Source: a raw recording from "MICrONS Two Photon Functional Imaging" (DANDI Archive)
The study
Excitatory neurons in about a cubic millimetre of one male mouse's visual cortex (75-81 days old), where the primary and three higher visual areas meet, were imaged over several days with a two-photon mesoscope. The same tissue was later reconstructed by electron microscopy to relate visual responses to synaptic wiring.

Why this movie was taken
It is one of many recordings in the collection, not chosen for what it shows, and may be uneventful. The mouse is awake, head-fixed on a treadmill, with the screen in its left visual field. Single grey panel: GCaMP6 in excitatory neurons, brighter as calcium rises with firing. One plane 240 µm deep (field 3 of 8), 1100 x 620 µm, 2.5 µm per pixel; 188 frames over 59.38 s, about 0.32 s apart. Screen: shifting wavy stripes until 3.8 s, then at 3.9-18.9, 19.0-34.0 and 34.0-49.0 s; film excerpt 49.1-59.0 s; rendered 3D scene from 59.1 s. Treadmill speed stays near zero (3 s means at most 0.4 cm/s); mean pupil radius is 34-46 camera pixels. Two raw frames averaged per frame, slight smoothing, fixed contrast, gamma 0.8; no motion or bleaching correction. The picture may be rotated or mirrored. Area borders are not marked.

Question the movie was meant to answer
Which neurons in this plane change brightness, when, and is there any relation to the stimulus on the screen or the animal's state?

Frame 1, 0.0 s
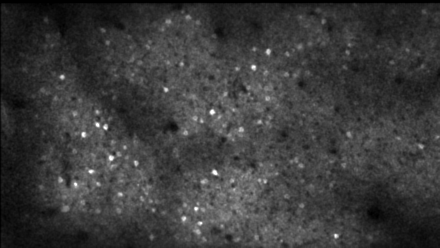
This plane, 240 µm down, lies in what is probably layer 2/3 of visual cortex, where excitatory pyramidal cells combine thalamus-driven input from layer 4 with input from neighbours and other areas, under the control of local inhibition. When such a cell spikes, calcium enters through voltage-gated channels and binds GCaMP6; the brightness rises quickly and decays over roughly a second, so each frame gives a blurred record of recent firing. The moving stripes, film and rendered scene will test which cells prefer which motion or pattern, while locomotion and arousal can change response gain; here the mouse is nearly still.

At this moment stripes are on the screen, and a few dozen somata stand out, several clustered on one side of a broad dark band, while most labelled cells barely exceed the haze of dendrites and axons around them. Some dim cells look like rings, as expected when GCaMP is kept out of the nucleus. The brightest, filled somata may be firing, or may simply express much indicator; one frame cannot separate these. The black round gaps are probably vessels crossing the plane, the small ones unlabelled cells or capillaries, and the broad band probably the shadow of a surface vessel.

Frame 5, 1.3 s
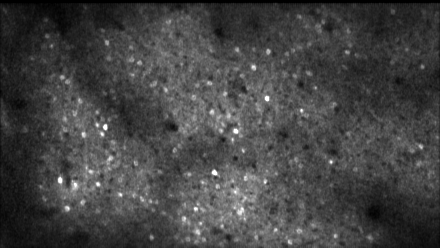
The network as a whole becomes more active while the stripes keep moving: within 1.3 s about 70 somata brighten clearly, fewer than 30 fade, and the neuropil brightens by nearly a fifth, so pooled firing probably rises across the plane. Two somata in the central patch jump from dim to bright within a single 0.3 s step and are still bright at 1.3 s, which suggests a spike burst followed by more spikes or slow indicator decay. A bright cell nearby fades over several frames, as do several somata beside the dark band, probably as calcium is pumped out after firing stops. This helps resolve the earlier ambiguity: those cells were active, not just rich in indicator. One soma with a short process stays bright, so it may be firing steadily or expressing heavily.

One of the newly active cells lies about 15 µm from a cell that fades, consistent with the largely intermixed tuning known in mouse cortex (PMC4974656), though tuning is not tested here. No stimulus switch occurred and the treadmill did not move, so changing stripe motion or ongoing network activity could drive this rise. Faint rings that appear by the end probably belong to the same rise, because the unlabelled gaps stay in place.

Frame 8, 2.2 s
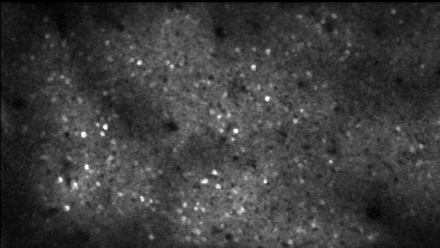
The active set keeps turning over while the stripes drift, and this time three neighbouring neurons are out of step. In the central-lower patch, two somata that were dim at 1.3 s brighten within about 0.6 s, while the bright cell with a short process, some 35 µm away, slowly fades. That decline suggests its earlier brightness was at least partly firing, not just heavy expression. One of the newcomers is already slightly dimmer by 2.2 s, whereas the other keeps its signal, probably through a longer spike train. Another soma nearby peaks by 1.6 s and then decays, and several cells on the other side of the dark band, across the field, brighten by 1.9 s.

Meanwhile the haze of dendrites and axons dims across much of the plane, so pooled input activity may be falling as single cells rise, though slight focus drift could also do this. The stimulus has not switched and the mouse is still; changing stripe motion or spontaneous activity could drive these cells.

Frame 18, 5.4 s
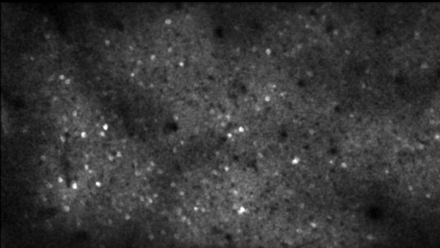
The network keeps handing activity from cell to cell, and the switch to a new stripe clip at 3.9 s brings no plane-wide burst: the neuropil had already begun a modest rise by 3.2 s and is falling again by 4.4 s. The trio in the central-lower patch, including the cell with a process, has lost roughly half its signal by 3.8 s and is close to background by 5.4 s. This slow decline fits calcium clearance after firing stops, and weakens the idea that heavy expression kept that cell bright.

Just above them, one soma fades while its touching neighbour lights up by 2.9 s and stays bright, so even adjacent cells probably receive different effective input. Farther across the plane, a neuron brightens from 3.2 to 3.8 s, too early for the switch to be its trigger, and holds its signal, probably through repeated spiking.

After the switch, a soma low in the central patch, modestly bright earlier, brightens strongly between 4.4 and 4.8 s. The new clip could have driven it, but a single response beside ongoing turnover cannot show this. Several cells beside the dark band stay bright across the switch.

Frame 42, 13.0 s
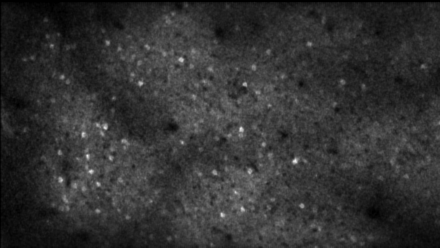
Within one uninterrupted stripe clip, neurons follow very different time courses, so the screen switch alone cannot be setting when they fire. Beside the dark band, two touching somata trade places: the upper is brighter at 5.4 s, the lower from 6.7 to 10.5 s, and the upper again by 11.7 s. This again suggests separate effective inputs to adjacent cells. A soma about 80 µm away flares by 6.0 s, holds its signal to about 8 s and then decays to background by 11 s. Across the band, another lights up by 10.5 s and fades through 13.0 s, as after one burst whose calcium is slowly cleared.

The low central soma that brightened after the switch dips by 7.3 s, recovers by 7.9 s and is much dimmer by 13.0 s, so it probably fired repeatedly. A cell farther across the plane fades, then returns by 11.7 s, perhaps as a preferred motion recurs.

Pooled activity also waxes and wanes: the count of bright somata and the neuropil rise together to about 8.6 s and again near 11 s, then fall, so that by 13.0 s the plane is the quietest it has been. The treadmill hardly moves, so locomotion does not explain this.

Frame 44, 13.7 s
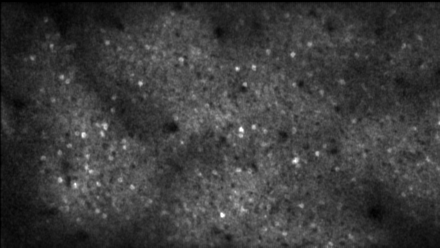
A loose group of neurons across the plane becomes active within about 0.7 s, midway through a stripe clip and just after the quiet moment at 13.0 s. Two central somata rise sharply by 13.3 s and hold their signal at 13.7 s, as after a spike burst or continued firing. Others, some 100-400 µm from these, are barely visible at 13.3 s and clear at 13.7 s, so recruitment is staggered rather than one synchronous volley. Low in the central patch, a soma about 50 µm from the one that brightened after the 3.9 s switch jumps in brightness, while that earlier cell stays dim, so neighbours again do not share one drive.

The balance is strongly towards gain: more than 40 somata brighten clearly and only a handful fade, and the neuropil rises by about a quarter, so the drop in pooled activity seen at 13.0 s was brief. A shared moment of stripe motion or a rise in network drive could recruit these cells; with no switch and no running, neither can be singled out. The unlabelled gaps keep their places even where their outlines vary, so focus drift is an unlikely main cause.

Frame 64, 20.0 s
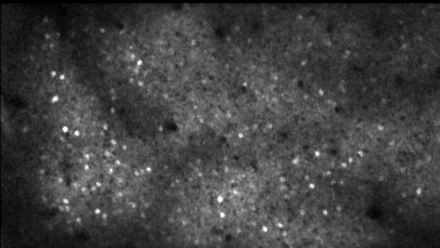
Many scattered neurons become active together shortly after the new stripe clip starts at 19.0 s, the strongest hint so far of a stimulus-linked response. Most of the group rises between 19.4 and 20.0 s: several somata beside the dark band, two neighbours about 30 µm apart strongly, a loose row of cells on the far side, and a soma about 40 µm from the low central cell that brightened at 13.7 s. A new pattern could drive cells matched to it or briefly release them from adaptation. Against this, a few band-side cells had already brightened by 18.7 s, and the treadmill registers slight movement (0.2 cm/s averaged over 18-21 s), so a small body movement or change in arousal could contribute.

Such group activity also does not need a switch. Mid-clip, many somata and the neuropil brighten together near 15 s, at least as strongly as after 19.0 s. The upper of the touching pair beside the band peaks around 14.9-16.8 s and then fades. Across the band, a soma lights up by 15.9 s and stays bright through the switch, as does one low in the plane that lit up by 17.5 s. These two probably kept firing, so the switch did not reset the whole network.

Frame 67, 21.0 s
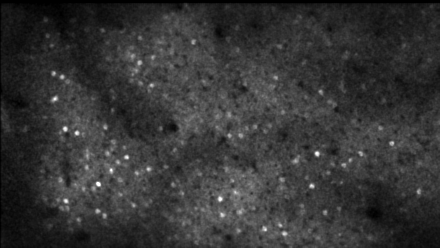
The group response that followed the 19.0 s switch is already breaking up, as a smaller second set of neurons fires about 1.5 s into the new clip. Beside the dark band, one soma climbs from modest to very bright by 20.6 s, and another, nearly invisible at 20.0 s, is clear by 21.0 s. A far-side cell also lights up by 20.6 s, so these onsets are scattered and staggered. Meanwhile several band-side somata and part of the far-side row fade, probably from adaptation or from stripes moving past their preferred motion, followed by calcium clearance.

Low in the plane, the low central cell dims and its recently recruited partner only slightly, while another soma, about 50 µm from the one that lit up at 17.5 s, brightens at 20.6 s. The two strongest band-side neighbours decay but stay bright. Overall losses dominate: the number of bright somata falls by nearly a third and the neuropil by about a fifth, consistent with a sharp drop in pooled firing.

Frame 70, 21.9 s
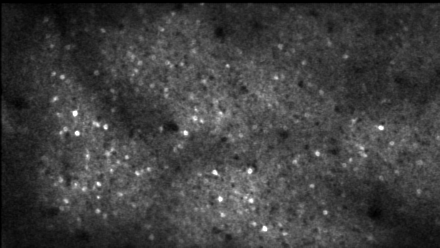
A second wave of firing recruits neurons across the plane almost 3 s into the stripe clip, the largest surge so far, and it comes in two steps. By 21.6 s, one soma beside the dark band, one on the far side and one in the central-lower patch have brightened strongly. By 21.9 s, a soma beside the vessel gap, a small cluster just above it and two more somata in the central-lower patch have joined, spread over roughly 200 µm. Rises this steep within one frame suggest spike bursts. The neuropil rebounds by more than a third from its low at 21.3 s, so pooled activity swings from a trough to a peak in about 0.6 s.

Some earlier responders are fading. Of the two strongest band-side neighbours, one fades from 21.0 s while the other, about 30 µm away, brightens again at 21.6 s, so they need not share the same drive. No stimulus switch occurs here, but the treadmill shows a small movement (0.4 cm/s averaged over 21-24 s) and the tissue shifts sideways by a few micrometres around 21.3-21.9 s. A slight body movement or arousal change is therefore a candidate beside stripe motion and internal drive. The movement may alter some faint signals, but it cannot easily produce strong, lasting rises in individual cells.

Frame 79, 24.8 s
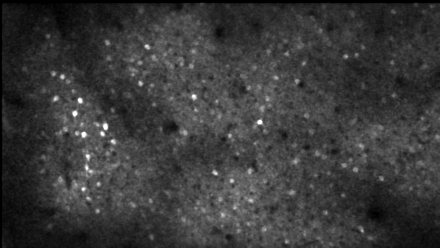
The second wave dies away and firing shifts toward the group beside the dark band, with no stimulus switch. The wave's far-side soma and most of its central-lower somata fade by 23.5-24.8 s, as expected when calcium is cleared after bursts. The neuropil dims with them, most clearly on the far side and low in the plane, so pooled activity probably falls there.

Beside the band, about five somata brighten between 22.9 and 23.8 s and stay bright at 24.8 s, while one of the bright neighbours fades. Their shared timing within roughly 150 µm suggests common drive, perhaps similar preferred motion or retinotopic position, though one episode cannot show this.

Above the vessel gap, activity passes across three somata within about 55 µm: the lowest peaks at 22.2 s, the middle brightens next, and the uppermost is strongest from 22.9 s. That could be stripes crossing neighbouring receptive fields, or chance. A dark gap inside the band-side group lengthens, so slight depth movement may add to some changes there.

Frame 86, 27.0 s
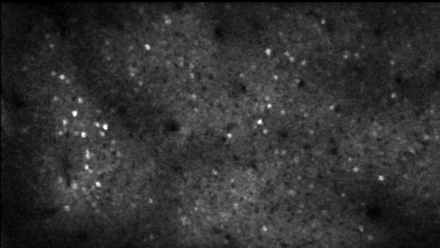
The brief rise in pooled activity ends while a core of neurons beside the dark band keeps its signal. The neuropil brightens across much of the plane by 25.4 s, then dims through 27.0 s. Beside the band, three of the brightest somata persist, which for over two seconds probably needs repeated spiking, while others of that group decay as calcium is cleared. If they shared a drive, it did not hold them together: one low soma in the group climbs by 26.7 s, and another brightens over the last two frames.

Elsewhere, single cells join at different times: a central soma by 25.1 s near one that stays bright, another by about 25.4-26.0 s, and one higher up abruptly at 26.7 s. A soma above the band fades and then relights at 26.7 s, suggesting a second burst. No switch or running accompanies this, so changing stripe motion or internal activity could be responsible. The gap inside the band-side group again changes outline, so slight depth movement may contribute locally.

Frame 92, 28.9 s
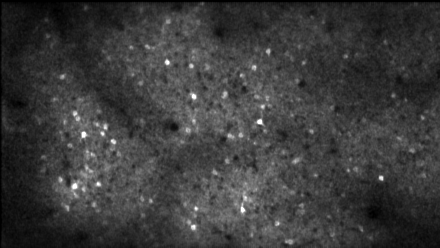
Firing shifts from the group beside the dark band to the central part of the plane, recruited one cell after another, still within the same stripe clip. Low in the central patch, a soma and a thin process reaching a second bright spot about 30 µm away emerge from 27.6 s and stay bright. Spikes spreading back into a dendrite could light that process, though the second spot may be a neighbouring soma. A cell beside the vessel gap rises from 27.6 s, peaks near 28.3 s and decays, like a brief burst. One higher up brightens abruptly at 28.3 s and two low ones by 28.6 s; another above the gap climbs in two steps, strongest at 28.9 s.

Beside the band, two bright somata fade while a lower one lights up by 27.9 s and persists. The neuropil brightens by 28.9 s, suggesting pooled activity is rising again. The vessel gap barely changes, arguing against focus drift; changing stripes or internal drive remain possible.

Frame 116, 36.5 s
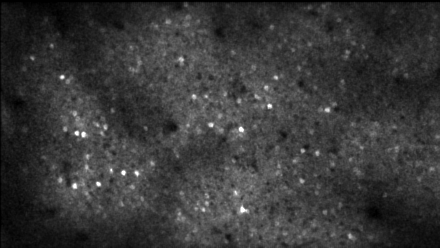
Two broad surges punctuate this stretch, one well before the switch to a new stripe clip at 34.0 s and one at the switch itself. By 29.8 s, scattered band-side, central and low somata light up together, some within a single frame, and the neuropil brightens by about a sixth, with no stimulus change and no treadmill movement. That weakens the link suggested after the 19.0 s switch. The central firing then breaks up, while a central soma and one higher up become bright by 32.7 s.

A second broad rise peaks at 34.0-34.3 s, when some 20 somata across the plane brighten in one frame and the neuropil rises with them. It coincides with the switch, but some of its cells were already climbing at 33.7 s, so the new clip cannot be its only cause. Smaller recruitment follows between 35.2 and 36.5 s, in a few central cells, one farther across and two somata about 35 µm apart below the band. One of that pair was bright at 32.7 s and dim by 35.9 s, so it probably fired a second burst, this time with its neighbour.

Inside the band-side group, one soma stays bright throughout, probably by repeated spiking, while a neighbour about 17 µm away brightens by 29.8 s, fades, and returns by 34.6 s.

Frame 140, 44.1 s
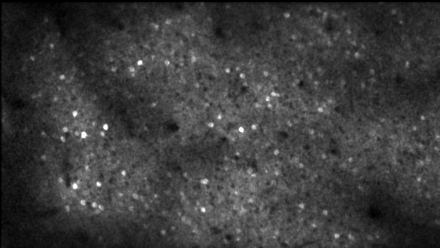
The active population swells briefly, thins out and is then rebuilt by a partly different set of cells within one stripe clip. Bright somata and neuropil rise together to 37.5 s, but most bright somata fade by 40.3 s, including the pair below the band, and the neuropil dims, so pooled activity probably falls. A low soma lights up even in this lull, and firing revives more widely from about 42.2 s: a central-lower pair lights up, one soma at the band's edge rises steeply by 42.9 s, and by 44.1 s a soma above the band and three low ones within about 50 µm join.

Some neurons are reused. Two low band-side somata dim and return, suggesting second bursts, as does one of the pair below the band, without its partner; their shared burst at 36.5 s therefore does not mean constant common drive. Of two adjacent bright somata, one fades while the other strengthens. Two spots about 26 µm apart, joined by a thin process, peak near 39.1 s, perhaps a soma and dendrite.

With no switch or running, recurring stripe motion or internal fluctuations could cause this lull and recovery. A dark gap lengthens, so slight depth movement may contribute locally.

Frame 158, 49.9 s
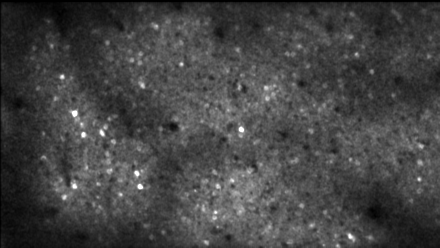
The film's onset at 49.1 s is followed within about 0.8 s by firing in scattered neurons, the surge most clearly timed to a switch so far. Between 48.9 and 49.9 s, bright somata increase by about 40% and the neuropil by nearly a third, most strongly in the central-lower patch. Of two somata below the dark band, roughly 34 µm apart, one goes from background to very bright by 49.5 s, while the other, half bright since 47.9 s, doubles. One low on the far side also brightens. Film contains edges and textures the stripes lack, so it may drive different cells; in other mice, movie and grating response strengths were uncorrelated across V1 neurons (PMC8397766). However, the treadmill also registers a small movement (0.4 cm/s averaged over 48-51 s), the pupil is starting to widen, and the main vessel gap briefly narrows. Arousal and slight tissue movement may therefore contribute.

Before the switch, turnover continued: two low central somata flare by 44.8-45.1 s and fade by about 47-48 s, and the band-edge soma decays. Two adjacent central cells are already bright at 48.9 s, so the film did not recruit them. One central soma remains bright, dipping at 47.9 s, probably through repeated spiking across both stimuli. A band-side soma dims through 47.3 s, then abruptly recovers by 47.9 s, suggesting renewed firing.

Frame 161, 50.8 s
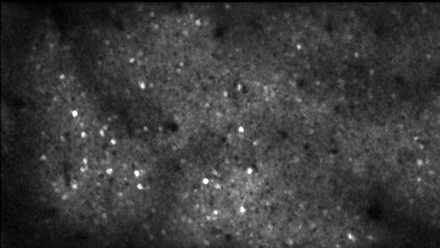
The film recruits a second, staggered set of neurons about 1.1-1.7 s after its onset, while part of the first group winds down. In the central-lower patch, one soma rises from modest at 49.9 s to very bright by 50.5 s. A second climbs over the same frames and is strongest at 50.8 s, and a third, within about 115 µm of both, lights up last, so this is not a single synchronous volley. Beside the dark band, several cells also strengthen, including two small neighbours that emerge by 50.5 s, apparently linked by a thin process. Two cells high in the plane brighten by then too.

Of the pair that was bright just after the film began, one stays bright and the other dims somewhat; several other band-side cells fade, consistent with calcium clearance. The neuropil falls back by about a seventh and the number of bright somata drops with it, so pooled activity is receding even as these cells join. The pattern of bright cells is already moving away from that of the last stripe clip. Changing film content could engage different feature preferences, but internal dynamics and the small movement near film onset remain possible contributors.

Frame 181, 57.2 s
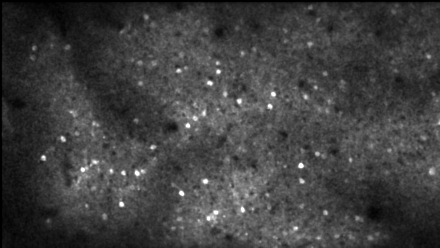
Under continuous film the network replaces its active set more completely than at any earlier point: correlation of the somatic pattern with that of the last stripe clip, about 0.8 just before the film, falls to about 0.3 by 54 s and stays low. Nearly all unlabelled gaps keep their places, so a different population is probably firing, although the gaps lose some contrast and a small depth shift may add to the change. Film content engaging other feature preferences is a plausible cause, with the widening pupil as a rival.

Some replacements fire far longer than a single burst would allow. In the central patch, two somata bright at 50.8 s fade to near background by 54.0 s. Others are recruited one by one: one higher up by 53.0 s, one low by 54.0 s, and one farther across by 54.9 s, joined at 56.2 s by a cell about 40 µm away. All stay bright to 57.2 s, probably through repeated spiking. By contrast, two neighbours above the band are bright together at 54.0 s and dim by 56.2 s, as after brief bursts.

At 57.2 s about 20 scattered somata brighten in one frame, a broad surge with no switch or running. Beside the vessel gap, three somata light up from the uppermost downward; only one of them clearly belonged to the trio active near 22-23 s, so the two sequences cannot be compared.

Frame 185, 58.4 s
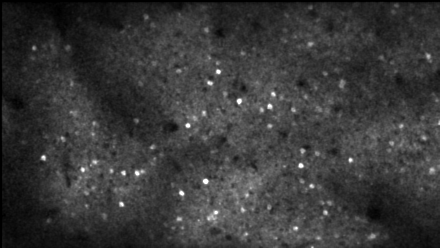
Under the still-running film, activity thins overall while a weaker, staggered set of neurons joins across the centre and far side. The cell that joined at 56.2 s fades while its bright neighbour, about 40 µm away, persists, so their pairing was brief. A soma low in the central patch also decays steadily, as do one higher up and one beside the dark band, consistent with calcium clearance. In the trio by the vessel gap, the upper two dim while the lowest stays bright, so it probably keeps firing.

Meanwhile two central somata emerge faintly at 57.8 s, and others nearby or farther across follow by 58.1-58.4 s, while a far-side cell strengthens from 57.5 s. These modest signals may reflect few spikes. The neuropil dims, suggesting less pooled activity, but dark gaps near the centre and inside the band-side group change outline, so slight depth movement could expose some faint cells. The rendered scene has not begun, leaving film content or internal drive as possible causes.

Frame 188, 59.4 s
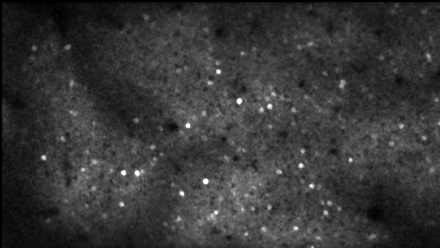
The plane is in a quiet phase as the film gives way to the rendered scene at 59.1 s, and the recording ends too soon to test a response to that scene. One soma below the dark band dips slightly at 58.7 s, then rises sharply in the 59.1 s frame and stays bright. This is probably a fresh spike burst, but it coincides with the switch, leaving little time for retinal and cortical delays and the indicator's rise, so late film content or internal drive is the likelier cause. Its partner about 35 µm away was already bright. These are the two positions that lit up together at 36.5 s; only the partner was bright after film onset, beside a different cell. So co-firing of two neighbours recurs without being fixed.

A soma above the band and two in the lower central area strengthen modestly by 59.4 s, while several central and band-side somata fade, as expected when calcium is cleared. The brightest central cells persist, probably still spiking. The gap inside the band-side group changes outline again, so slight depth movement could explain some of the faint changes there.

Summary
Pyramidal cells in probable layer 2/3 integrate visual, local and longer-range input. GCaMP6 reports their spiking as fast rises and slower decays. Throughout the movie, a sparse, changing minority was bright while others faded, and this turnover was punctuated by brief surges across the plane. The clearest came at 1.3, 15, 20, 21.9-22.2, 29.8, 34.0, 49.9 and 57.2 s, with lulls at 13.0, 21.3, 27 and 40 s. Bright somata and neuropil rose and fell together. Firing favoured neurons beside the dark band at 22.9-24.8 s before central cells joined (27.6-28.9 s). Under the film from 49.1 s, the active population was replaced over about five seconds by a largely different set.

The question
Partly answered. Scattered somata brighten and fade at different times, many within one 0.3 s frame. Individual surges are only loosely tied to the screen: they followed the switches at 19.0 and 49.1 s and coincided with that at 34.0 s, where some cells rose first, but similar or larger ones came mid-clip (1.3, 15, 22, 29.8, 57.2 s). The strongest sign of a stimulus effect is slower. The stripe-to-stripe switches at 19.0 and 34.0 s left the set of active cells about as similar as at any other moment, whereas the change from stripes to film brought the largest turnover in the recording. As to state, the largest surge (22 s) and the film-onset surge fell in the two periods with most treadmill movement (still only 0.4 cm/s averaged over 3 s), with slight tissue shifts; several others came with no treadmill movement. The pupil, near 41-45 camera pixels at first, narrowed to about 35 from 30 to 48 s and widened to 46 during the film. Across the movie its size did not track the number of bright cells, but its widening overlaps the film, so arousal and stimulus cannot be separated there. Each event was seen once, so tuning cannot be assigned, and the rendered scene was too brief to judge.

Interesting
First, the film's new population. Activity-pattern correlation with the last stripe clip falls from about 0.8 to 0.25, and two band-side somata bright at 0.0, 13.7, 24.8 and 49.9 s are silent at 59.4 s. In other mice, V1 neurons' movie and grating response strengths were uncorrelated (PMC8397766). About 96% of unlabelled gaps persist, so depth movement is probably a minor cause. I am fairly confident of the change, less of its cause; alternating stripes and film in shuffled order, with pupil monitored, would test it.

Second, surges without a switch. They may reflect a preferred stripe motion shared by many cells, or internal drive. Repeating identical clips and aligning surges to stripe direction and body movement would separate these.

Third, proximity predicts little. Neighbours often alternate (the touching pair, 5.4-11.7 s), and two somata 35 µm apart fire together at 36.5 and 59.4 s but separately between. Across active cells, pairs 30-100 µm apart were no more correlated than distant pairs, whereas measured tuning elsewhere shows weak clustering with a length constant near 40 µm (PMC4974656). One minute cannot settle this; correlations across repeats, compared with the electron-microscopy wiring, would.

